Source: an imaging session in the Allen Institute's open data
# The rewarded neuron did not change, but two of its neighbours did

For about 40 minutes, one neuron in a mouse's motor cortex controlled the animal's access to water. Mice usually learn to drive such a neuron harder within minutes. This mouse did not, and the experimenter's note on the session reads "no learning".

The circuit around that neuron was far from static. One neighbouring cell responded strongly to the start of trials for three minutes, all but stopped for about nine, returned and faded again. Another swung about threefold in strength, on a different schedule. Neither cell controlled the reward. The session therefore shows how much single cortical neurons can change while performance stays level. It also shows where rewards come from without improvement: here, from ordinary bursts, helped by the cell's response to trial start and apparently to the moving water port itself.

## The circuit and the task

Layer 2/3 of motor cortex contains excitatory pyramidal cells that combine input from sensory cortex, thalamus and frontal areas. They excite one another and drive the deeper neurons that carry commands out of the cortex. Their activity normally affects the world through many intervening steps, so it is hard to say which cell ought to change during learning. A brain-computer interface removes that ambiguity by making reward depend on one chosen cell, the conditioned neuron.

In one study of this kind of task, the conditioned neuron's activity roughly doubled by the fortieth trial, while most surrounding cells changed little (Daie and colleagues, 2026, bioRxiv preprint).

The mouse was a head-fixed female, almost four months old, whose excitatory neurons made the calcium indicator jGCaMP8s. A two-photon microscope followed 24 hand-picked cells 30 times a second, 210 micrometres deep in primary motor cortex. "Neighbour" here means a cell in the same field, which was about 0.7 mm across. Activity is given as a percentage of each cell's resting fluorescence, an indirect measure of firing.

Each trial began with the water port withdrawing to its starting position, followed 0.18 seconds later by a tone. Whenever the conditioned neuron's brightness exceeded a threshold during a trial, the port stepped towards the mouth. If it covered 6 mm within ten seconds, a lick released water. After a few minutes of rest and a nine-trial false start, the mouse ran 183 trials and won 78. The last seven trials, all failures, coincided with an abrupt darkening of the image and are left out below. The mouse knew how to collect its water, typically licking 0.09 seconds after the port arrived.

## The conditioned neuron burst no more often for water than at rest

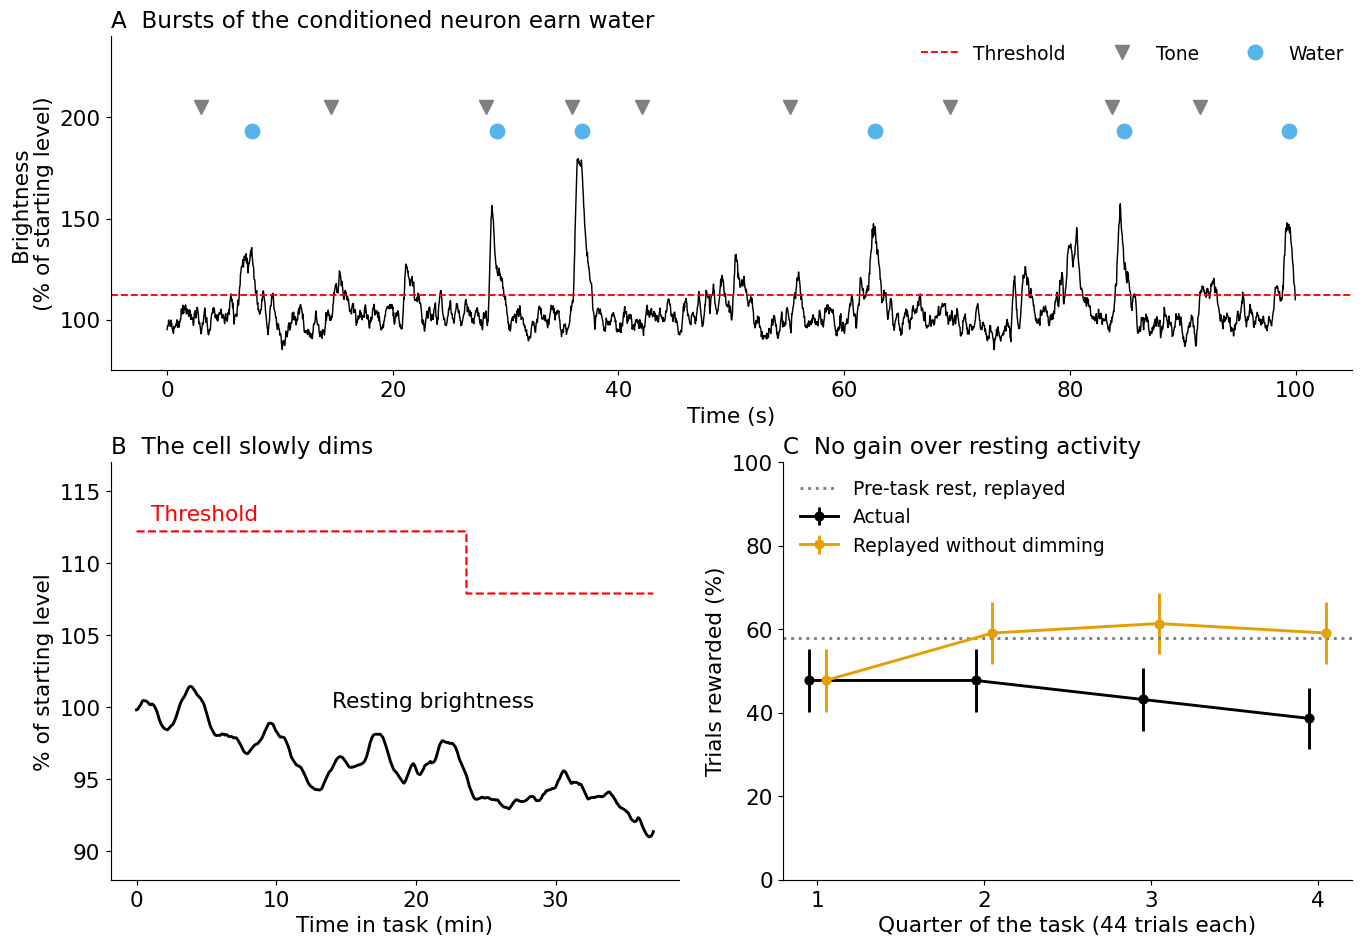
The conditioned neuron moved the port mainly in brief bursts, meaning rises of more than 30% above rest (panel A). Such a burst accompanied 86% of successes. The cell produced 3.1 bursts a minute during the task and three to four a minute during the short rest beforehand. Their typical size was nearly the same, about 45% and 47%.

Success rates in the four quarters of the task were 48%, 48%, 43% and 39%. The cell's trial-start response, its average rise over about the first second after the tone, was 8%, 13%, 8% and 7%. Neither showed a reliable trend.

The apparatus was working against the animal. The cell's resting brightness sank by 8%, perhaps through bleaching, so the same burst bought less movement of the port. One lowering of the threshold, at minute 24, made up about half of the loss (panel B).

Dimming did not conceal substantial learning, however. Replaying the recorded activity through a fitted version of the port's rule reproduces 97% of trial outcomes. With brightness and threshold held at their starting values, the replay wins 48%, 59%, 61% and 59% of trials by quarter, a rise within chance variation (panel C). Activity from the rest period, scaled to the same brightness, would have won 58%, against 57% for the task as a whole. That is a rough estimate from under four minutes of rest, but spontaneous bursting seems enough to account for most rewards.

## Trial start recruited an ensemble that included the conditioned neuron

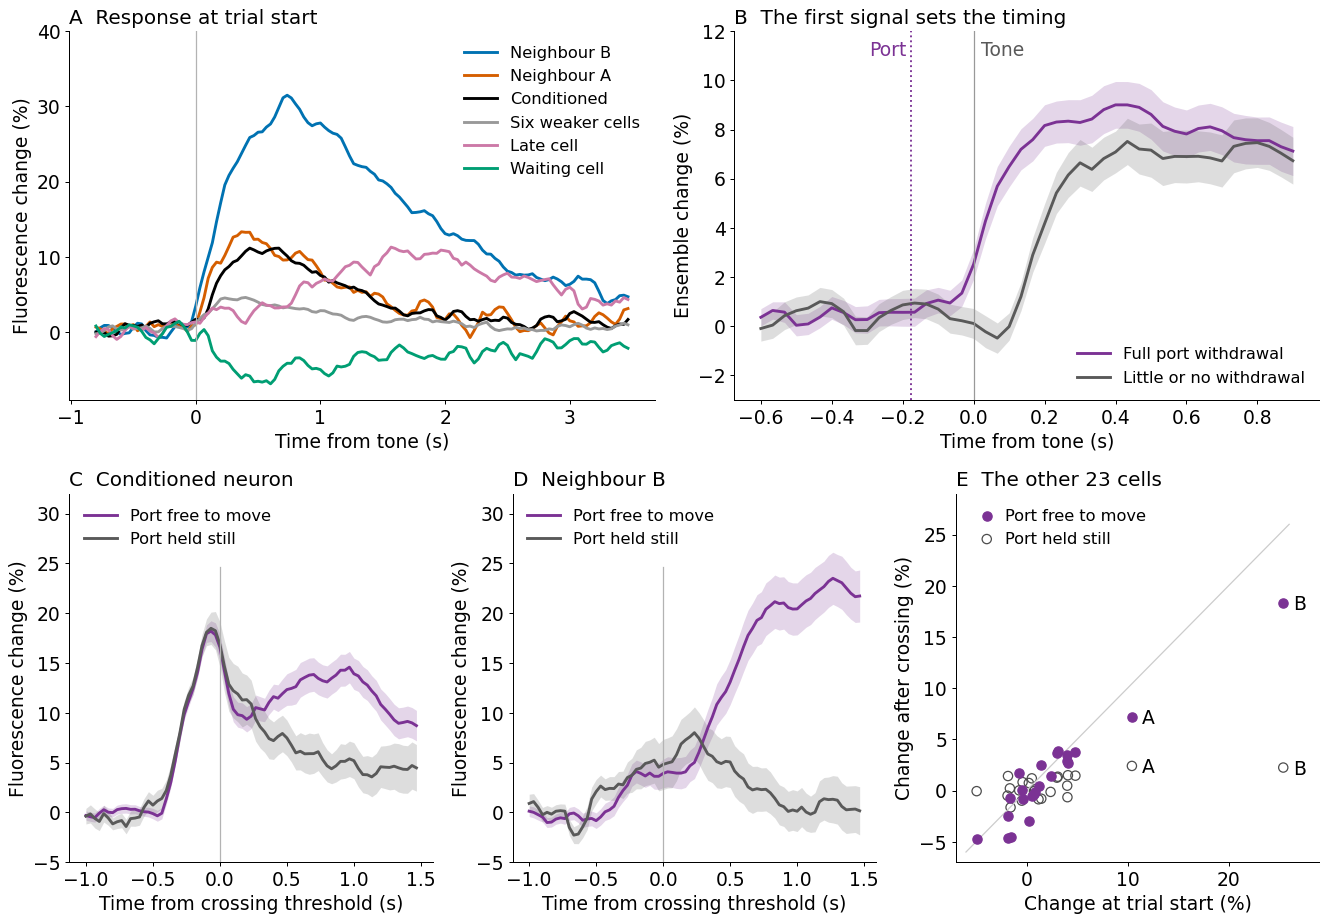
The task did shape when the bursts came. The first second of each trial made up 8% of the time but held 28% of burst onsets. Twenty-four trials were won within two seconds, where randomly timed trials would have given about ten. The trial-start response was already present in the first twenty trials and did not grow.

The conditioned neuron had company. Eleven of the 24 cells brightened reliably at trial start and four dimmed. Nine formed a clear, fast group, here called the ensemble (panel A). It comprised the conditioned neuron, with an average response of 9%, neighbour A with 11%, neighbour B with 26%, and six weaker cells with 2–5%, small enough to include light from surrounding fibres. All nine reached half their peak within 0.2 seconds of the tone, too close together to establish a firm order. A "late cell" peaked at 1.6 seconds. The most strongly suppressed neuron fell by 5%. It is called the "waiting cell" here because it was most active between these events.

The ensemble answered whichever signal came first (panel B). After a success, the port had to make its full return journey, and the ensemble reached half strength just 0.03 seconds after the tone. After trials in which the port had advanced less than 2 mm, the ensemble took 0.18 seconds. The difference of 0.15 seconds (95% interval 0.12–0.19) is close to the withdrawal's 0.18-second head start. Recent reward was not required, since longer withdrawals after failures also brought an early response, at 0.08 seconds. The eventual response was similar after full and short withdrawals, 8% and 7%.

A moving port and a tone thus seem to set off the same event after about the same delay. These cells probably receive a common signal to orient or act, which cares little about what triggered it.

## The advancing port appeared to re-excite the neuron that moved it

The conditioned neuron also burst about 75 times well after the tone. The other 23 cells then behaved much as they did at trial start, with a rank correlation of about 0.9 between the two patterns. But four fifths of these bursts set the port moving, which was itself a signal.

The pauses between trials separate the two, because the port then stayed still whatever the neuron did. After a quiet interval, the neuron crossed threshold 128 times in mid-trial and 52 times between trials, with the same initial rise (panel C). When the port was free to move, neighbour B followed about 0.4 seconds later and rose by 18% (panel D). Neighbour A rose by 7% and the waiting cell fell by 5%. With the port still, the three changed by only 2%, 2% and 0%, and little of the trial-start pattern remained (panel E). Licking the port was not required, as B rose by 13% after mid-trial crossings without lick contact.

The conditioned neuron itself rose a second time when the port moved. Over the following second it averaged 13% above its earlier level, against 5% with the port still, and spent about twice as long over threshold. This suggests a positive feedback loop running through the apparatus: a small fluctuation moves the port, the port excites the ensemble, and the conditioned neuron moves the port further. The mouse may also have been less attentive between trials, so the comparison is not a perfect control.

The ensemble was only loosely bound without an outside signal. During rest, cells recruited by the tone tended to fluctuate with the conditioned neuron, but the match was moderate (about 0.5), and B rose by only 5% during that neuron's bursts.

The cells could be responding to the sight, sound or touch of the port, or to the mouse's own reaction. Ensemble activity correlated with small sideways shifts of the brain, at about 0.35 overall and 0.2 without licking. Those shifts, sampled every four seconds, were typically half a micrometre, and the large responses had the quick rise and slow decay of calcium signals. The shifts are better read as a sign that the mouse moved than as the source of those responses. Even in visual cortex, responses to sounds can be predicted from the small movements the sounds provoke (Bimbard and colleagues, 2023, Nature Neuroscience). A reasonable guess is that tone and port each provoked a twitch or postural adjustment. No video was available to check.

## Two neighbours switched strength for minutes at a time

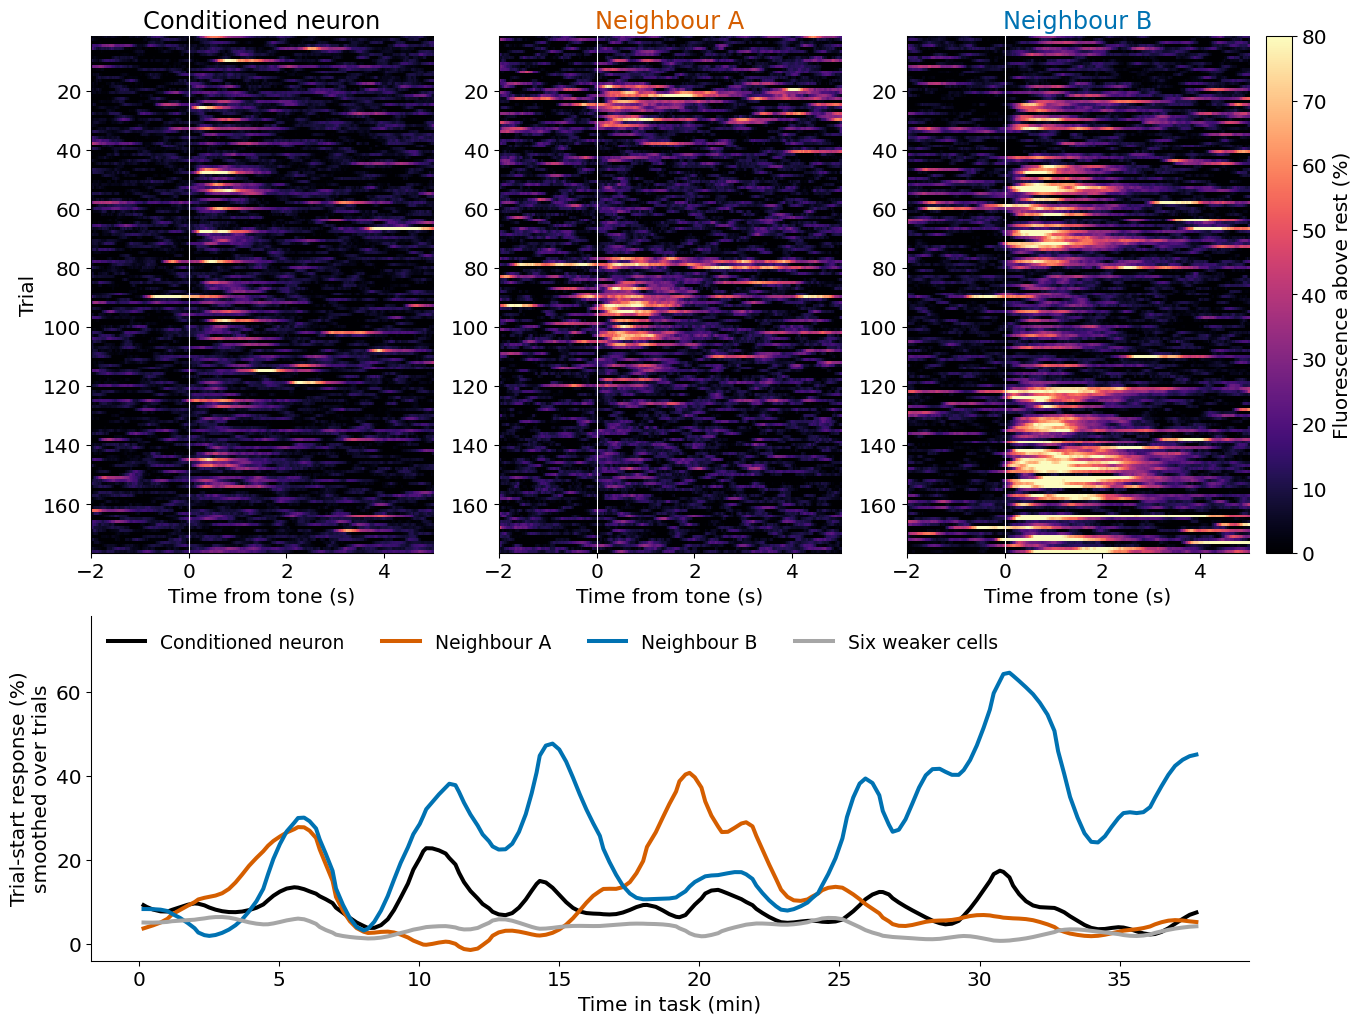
The ensemble's average pattern hides the most striking feature of the session. In the upper panels each row is a trial. The conditioned neuron's large responses are scattered through the session, whereas those of neighbours A and B come in blocks.

Neighbour A had two strong spells, from about minute 4 to 7 and, after a flurry at minute 16, from minute 18 to 22.5. Within them its trial-start response averaged 32%, and outside them 5%. It exceeded 20% on 26 of 35 trials inside the spells and on only 6 of 140 outside. The conditioned neuron barely registered the difference. It responded with 11% during A's spells and 9% otherwise, and the mouse won 46% and 44% of trials.

Neighbour B kept another schedule. It averaged 12% over the first ten minutes, 34% until minute 17, 12% until minute 25 and 41% thereafter. Its last increase was abrupt. After a dozen mostly weak trials, it gave successive responses of 59%, 49%, 53% and 82%.

These boundaries were drawn after seeing the activity, which flatters the contrasts. The persistence itself does not depend on them. In both cells, one trial's response predicted the next five with an average correlation of about 0.24, which none of 1,000 shuffled trial orders reached. The memory faded over roughly a dozen trials, or two to three minutes. The conditioned neuron had none (−0.02), and no other cell exceeded 0.09, though switching would be harder to see in the faint cells.

The switches reached beyond the response to the tone. During the conditioned neuron's later bursts, most of which moved the port, B reached 14%, 52%, 15% and 52% in its four successive periods. A reached about 30% inside its spells and 13% outside. Each cell's answers to the tone and to the port thus waxed and waned together.

Drifting focus is an unlikely cause. Estimated depth stayed mostly within 2 micrometres of its target and changed by less than one across B's abrupt increase, when B's resting brightness changed by only a few per cent. A's resting brightness was almost identical in its second spell and in the quiet period before it. A single change in arousal also fits poorly, since A was at its strongest while B was weak. Nor is there good evidence that the two competed, as both were strong around minute six. With the slow swings set aside, they varied together from trial to trial (correlation 0.31), as did B and the conditioned neuron (0.48).

The simplest reading is a fast input shared across the ensemble, combined with a slow gain that differs from cell to cell. Its mechanism is a guess. Slow changes in excitability or local inhibition could carry a cell across its firing threshold, turning a steady input into an on-and-off output. Modelling shows that fluctuating excitability can make ensembles drift (Delamare and colleagues, 2024, eLife). Alternatively, the mouse may have changed posture every few minutes, with A and B each preferring a different movement. This recording cannot separate the two.

## Drinking dimmed two thirds of the cells

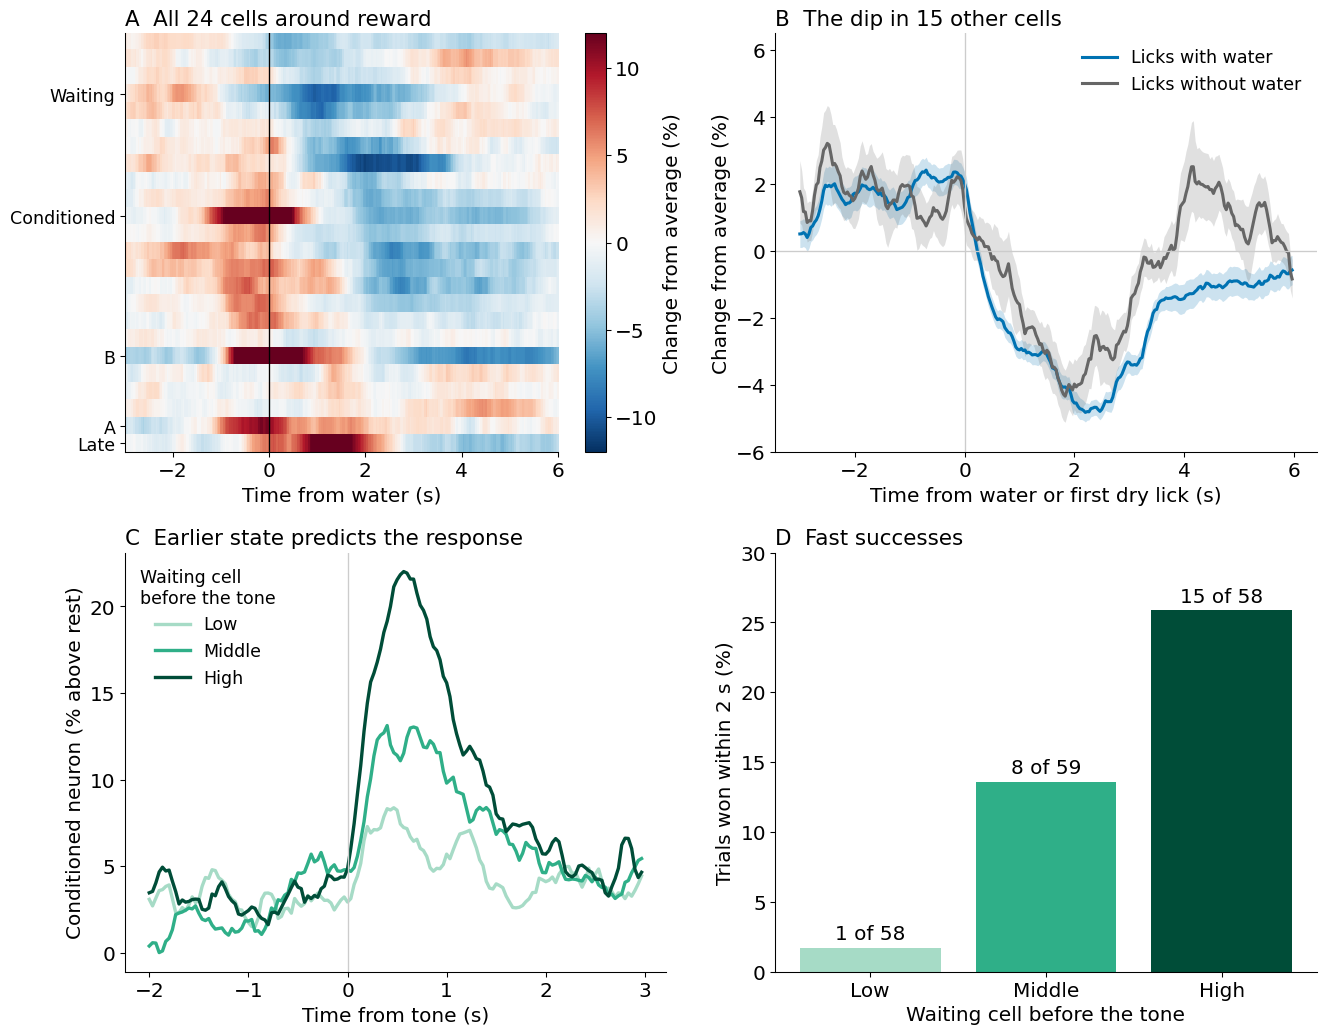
Between one and three seconds after water, 16 of the 24 cells, including the conditioned neuron, fell reliably below their session average, typically by about 3%. Only three were above it. The late cell was the clearest exception, peaking 17% above its average at 1.3 seconds, during licking (panel A).

The dip was very dependable. Averaged over the 15 suppressed cells other than the conditioned neuron, it appeared after 76 of 77 rewards and did not weaken over the session. It was deepest at 2.2 seconds, just after the typical 1.7-second lick bout had ended. It had half recovered by 3.4 seconds and left a shallow tail lasting to about six (panel B).

Cells reached their low points in a repeatable order, from 0.2 to 2.8 seconds after water. Those recruited at trial start came later, probably because their calcium signals first had to decay. This spread of timing and the rise of the late cell argue against a uniform darkening of the image. Drinking shifted the brain by one to two micrometres, but larger shifts did not bring deeper dips. Many bright and faint cells lost a similar absolute amount of light, however, so part of the dip may belong to surrounding fibres or blood volume.

Water was not essential. Fifteen dry lick bouts, well separated from any reward, produced most of the dip (3.1% against about 4%). Port advances without licking left only 1.4%. The suppression therefore probably reflects a switch into licking more than a signal of reward value. These cells may lose their input, or be inhibited, while circuits for the tongue and jaw take over.

## The state before the tone partly foretold the response

The waiting cell's activity in the second before a trial predicted what the conditioned neuron would do next. When the waiting cell was in the lowest, middle or highest third of its range, the conditioned neuron's trial-start response was 4%, 8% or 15%, from similar starting levels (panel C). Wins within two seconds numbered 1 of 58, 8 of 59 and 15 of 58 (panel D). Neighbour B carried the opposite message: if it was already active before the tone, the conditioned neuron responded less.

The waiting cell is a selected example, but the effect held without selection. The 23 other cells together predicted the conditioned neuron's response on held-out trials with a correlation of 0.29. That is a modest effect, and it was clear only on trials that followed a success. It fell to 0.21 after allowing for the previous outcome, recent bursts and licks, time in the session and the conditioned neuron's own prior activity.

Reward tended to leave the circuit in the unfavourable state. The next tone came about 6.7 seconds after water, when the waiting cell stood 6% above rest, compared with 11% after a failure. The mouse won only 34% of trials that followed a success, against 52% of those that followed a failure. The conditioned neuron's rise was similar in the two cases, but after water it started about two percentage points lower, perhaps still in the tail of its dip.

One interpretation is that the waiting cell marks a still, ready animal, from which the tone can launch a full movement. An animal that is already moving, or finishing a drink, would respond less. Daie and colleagues also found that activity before a trial predicted the conditioned neuron's response, and that learning-related changes in connectivity were concentrated in neurons active then. The waiting cell could be such a neuron, but nothing here shows that it drives the conditioned neuron.

## What this session can and cannot say

In this one mouse, the conditioned neuron was a steady member of an ensemble that answered both the tone and the moving port. Two other members changed severalfold over minutes, with no matching change in performance. A comparison of early and late trials would have made neighbour B look like a cell that had learned, since its response grew from 12% in the first quarter to 44% in the last. Its reversal in between, and the level success rate, warn against that reading.

Why learning failed is unknown. Daie and colleagues chose cells with weak trial-start responses, whereas this one had the third strongest of the 24. Its existing activity already paid on nearly half of trials, so the incentive to change may have been weak. There is also an unresolved possibility of deliberate interference. The mouse had received a virus whose cargo the records do not describe, and the task program reserved a short period after every trial for light stimulation. The cells showed no step in brightness when that period began or ended, and the records do not establish that light was delivered. The session should not be assumed to represent either a normal animal or a blockade of plasticity.

